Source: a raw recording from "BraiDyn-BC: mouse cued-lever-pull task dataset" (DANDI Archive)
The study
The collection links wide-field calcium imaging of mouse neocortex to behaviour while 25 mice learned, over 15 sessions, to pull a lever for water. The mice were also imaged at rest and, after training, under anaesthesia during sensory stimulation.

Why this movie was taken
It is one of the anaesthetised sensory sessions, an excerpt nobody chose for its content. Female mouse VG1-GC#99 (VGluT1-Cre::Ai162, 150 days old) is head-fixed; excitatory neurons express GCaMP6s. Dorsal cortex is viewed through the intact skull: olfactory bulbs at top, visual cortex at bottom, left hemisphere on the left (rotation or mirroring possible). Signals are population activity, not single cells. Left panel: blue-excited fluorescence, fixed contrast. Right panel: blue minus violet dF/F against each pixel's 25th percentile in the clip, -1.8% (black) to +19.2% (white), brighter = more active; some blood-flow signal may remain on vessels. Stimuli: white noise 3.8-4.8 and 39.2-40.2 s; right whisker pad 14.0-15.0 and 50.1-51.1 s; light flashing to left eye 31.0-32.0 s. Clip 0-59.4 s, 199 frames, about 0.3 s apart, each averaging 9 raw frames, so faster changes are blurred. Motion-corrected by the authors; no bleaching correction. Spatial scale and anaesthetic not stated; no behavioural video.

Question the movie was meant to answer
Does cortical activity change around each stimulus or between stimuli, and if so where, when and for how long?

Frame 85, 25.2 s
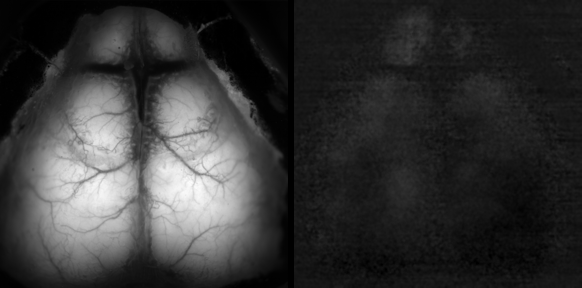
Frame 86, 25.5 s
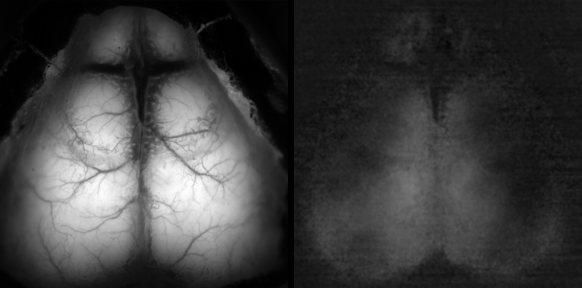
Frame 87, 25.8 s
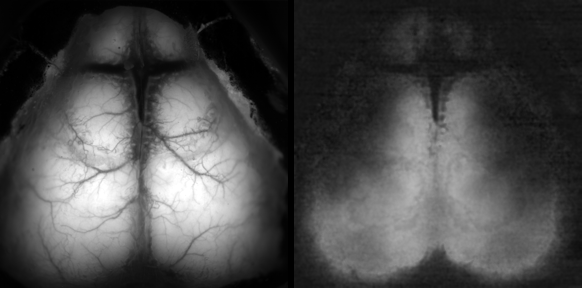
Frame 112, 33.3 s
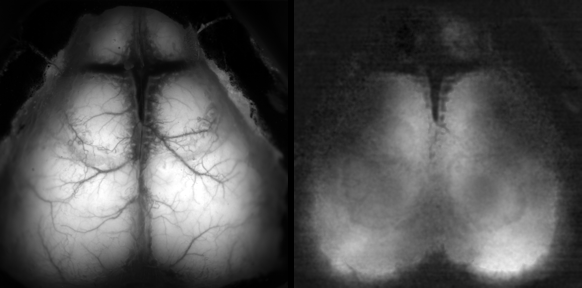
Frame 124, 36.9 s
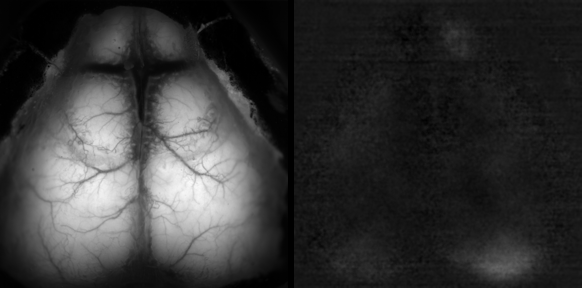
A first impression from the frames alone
A bilateral anterolateral frontal network fires by itself while the rest of cortex is quiet. Frames show paired frontal brightening with little medial or posterior activity, for example at 21.3, 24.6, 35.4, 43.5, 45.6-47.4, 55.5-55.8 and 57.0 s. Events recur about one to three seconds apart and also interrupt burst declines (6.9, 41.7 s). Spontaneous cortical activity is often bilateral under anaesthesia, but the background does not predict a frontal rhythm separate from the global bursts. Inference: a separate frontal-motor circuit, orofacial or breathing-related activity, or brief lightening of anaesthesia. Small shifts beside the head accompany some events but not others, so movement is not a complete explanation.

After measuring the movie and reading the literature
Front-side cortex fires alone under anaesthesia
In a one-minute recording of one anaesthetised mouse, matching patches at the front sides of both brain halves lit up by themselves 16 times, 11 of them while the measured middle and back of the cortex was quiet, for reasons not tested here; tiny image shifts that came with about half of the flashes may be a side effect of the image-alignment software rather than movement.

What could not be tested comes first. There is no EEG, face video, respiration or depth record, so the cause of these events is open.

What is seen: mouse VG1-GC#99, under fentanyl, midazolam and medetomidine, has nine global bursts in one minute. A fixed rule finds 16 frontal events. In 11 of 16, medial and posterior cortex is near baseline; in 5 it is still falling after a burst. Frontal signal rises 1.5-5%. The sides move together (r=0.99), unrelated to right visual cortex (r=0.00), but partly related to S1 (0.54) and medial cortex (0.36); one event spreads medially. Blue light alone shows the patches; subtraction adds 15-20%. Intervals are irregular, without a spectral peak (p=0.70), so 'rhythm' is dropped.

Small vertical shifts accompany 9 of 16 events, more than chance (9 of 12 onsets, 1.9 expected) and larger for larger events. That supports movement. But the authors aligned each blue frame to the mean blue image. Registering a motionless image multiplied by measured activity reproduces the shifts well in four movies (r 0.82-0.86). In this movie it gives r=0.50 and AUC 0.976, half the observed size, and opposite shifts during bursts that are not seen. Registration bias is likely but unproven; the shifts decide neither way. They cannot make the signal: at most 0.25%.

Could processing make the events? Nine-frame averaging blurs lags and could hide fast spread or a left-right delay, but cannot create bilateral frontal selectivity. The 25th-percentile baseline moves levels, not transients; two weak events rise only from below baseline. The excerpt is one of fifteen minutes, so frequency may be unrepresentative. Flat projection cannot show depth.

How general? Isolated firing is clear in 1 of 3 anaesthetised mice: the others give 5 and 1 events, mostly over posterior activity. A similar component appears in 4 of 4 other movies (r 0.83-0.89), including two awake clips of this mouse, but the best of six was picked and smooth cortex can tile this way. Frontal or orofacial motor identity is inferred from position.

The source paper, in passages read, averages these sessions into sensory maps. The nearest opened work, PMC5648115, shows anterior-posterior dissociation and homotopic coupling under ketamine/xylazine. What remains new is small: discrete frontal events between bursts in one mouse under another anaesthetic. Two likely close papers could not be opened. I judge it a new case of a known kind. Decisive checks: the full session in separate channels, unregistered frames, EEG and face EMG.

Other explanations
1. Unseen orofacial movement or lightening of anaesthesia (about 20%; not testable here). For: 9 of 12 shift onsets fall in a frontal rise (1.9 expected, p<0.001); shift rises with event size (rho 0.74, n=15, p=0.002); 9 of 16 events carry a shift. Against: 7 of 16 have none, with nearly the same map (shifted against unshifted r=0.91), and frontal change tends to precede the shift (r=0.40 one frame earlier, 0.34 at the same frame). Registering a motionless image multiplied by the measured activity predicts the shifts: r=0.84, 0.86, 0.82, 0.85 in four movies, but only r=0.50 (AUC 0.976) in this one. Against that account in this movie: predicted shifts are about half the size (0.04 against 0.09 px), predicted opposite shifts during bursts (to -0.07) are absent (-0.02 at most), and 57.0 s is predicted as high as 21.6 s but shows none. My test used cross-correlation, not the authors' NoRMCorre code, and the input activity comes from the same registered frames. Registration bias is thus likely, not proven; shifts are ambiguous evidence for movement.
2. Shift producing the brightening: about 1%; roughly tenfold too small.
3. Blood flow or subtraction: about 3%; blue alone shows it, real violet not available.
4. Breathing: about 4%; no periodicity and FL_L-OB_L r=-0.07, but 0.3 s frames alias breathing, so weakly excluded.
5. Stimulus response: about 2%; events come 1.5-16.6 s after the last stimulus onset; listed, not formally tested, with five stimuli.

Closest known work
Nearest opened: PMC5648115 (Wright 2017). GCaMP6, ketamine/xylazine: anterior somatomotor cortex anti-correlated with posterior cortex, leading by <=0.08 s, strong homotopic coupling. Same: bilateral anterior cortex dissociated from posterior. Left as new: discrete frontal-only events seconds apart between global bursts, under another anaesthetic, in one mouse.
PMC7835516 (Ming 2021; opened): rat isoflurane burst suppression; shifting foci, later waves in a burst may stay local. Differs: rat, no fixed anterolateral site, within bursts.
PMC11116703 (opened): group ICA, mice under isoflurane; separable somatomotor components. No isolated frontal event in the passages read.
PMC5401891 (Shimaoka 2017; opened): says local and global waves form a continuum; its window did not extend to the very lateral and frontal regions.
PMC5328594 (opened): spontaneous regional motifs in anaesthetised and awake mice.
Not open: PMC6608481, PMC3928052, PMC7923673. The first two, on somatomotor mapping and regional motifs, are likely close, so novelty is not established.

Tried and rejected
Shift as source of brightening (too small). Violet/blood-flow source (no matching patch in derived violet). Periodic rhythm (p=0.70). Olfactory-bulb coupling, left bulb only. Shift as proof of movement: looked strong, then found ambiguous, because registration bias predicts its timing but not its full size in this movie. First simulation failed on a library argument; redone and checked with a known 0.5 px shift. Not run for want of data: violet movie, unregistered frames, full session, EEG, EMG, respiration.

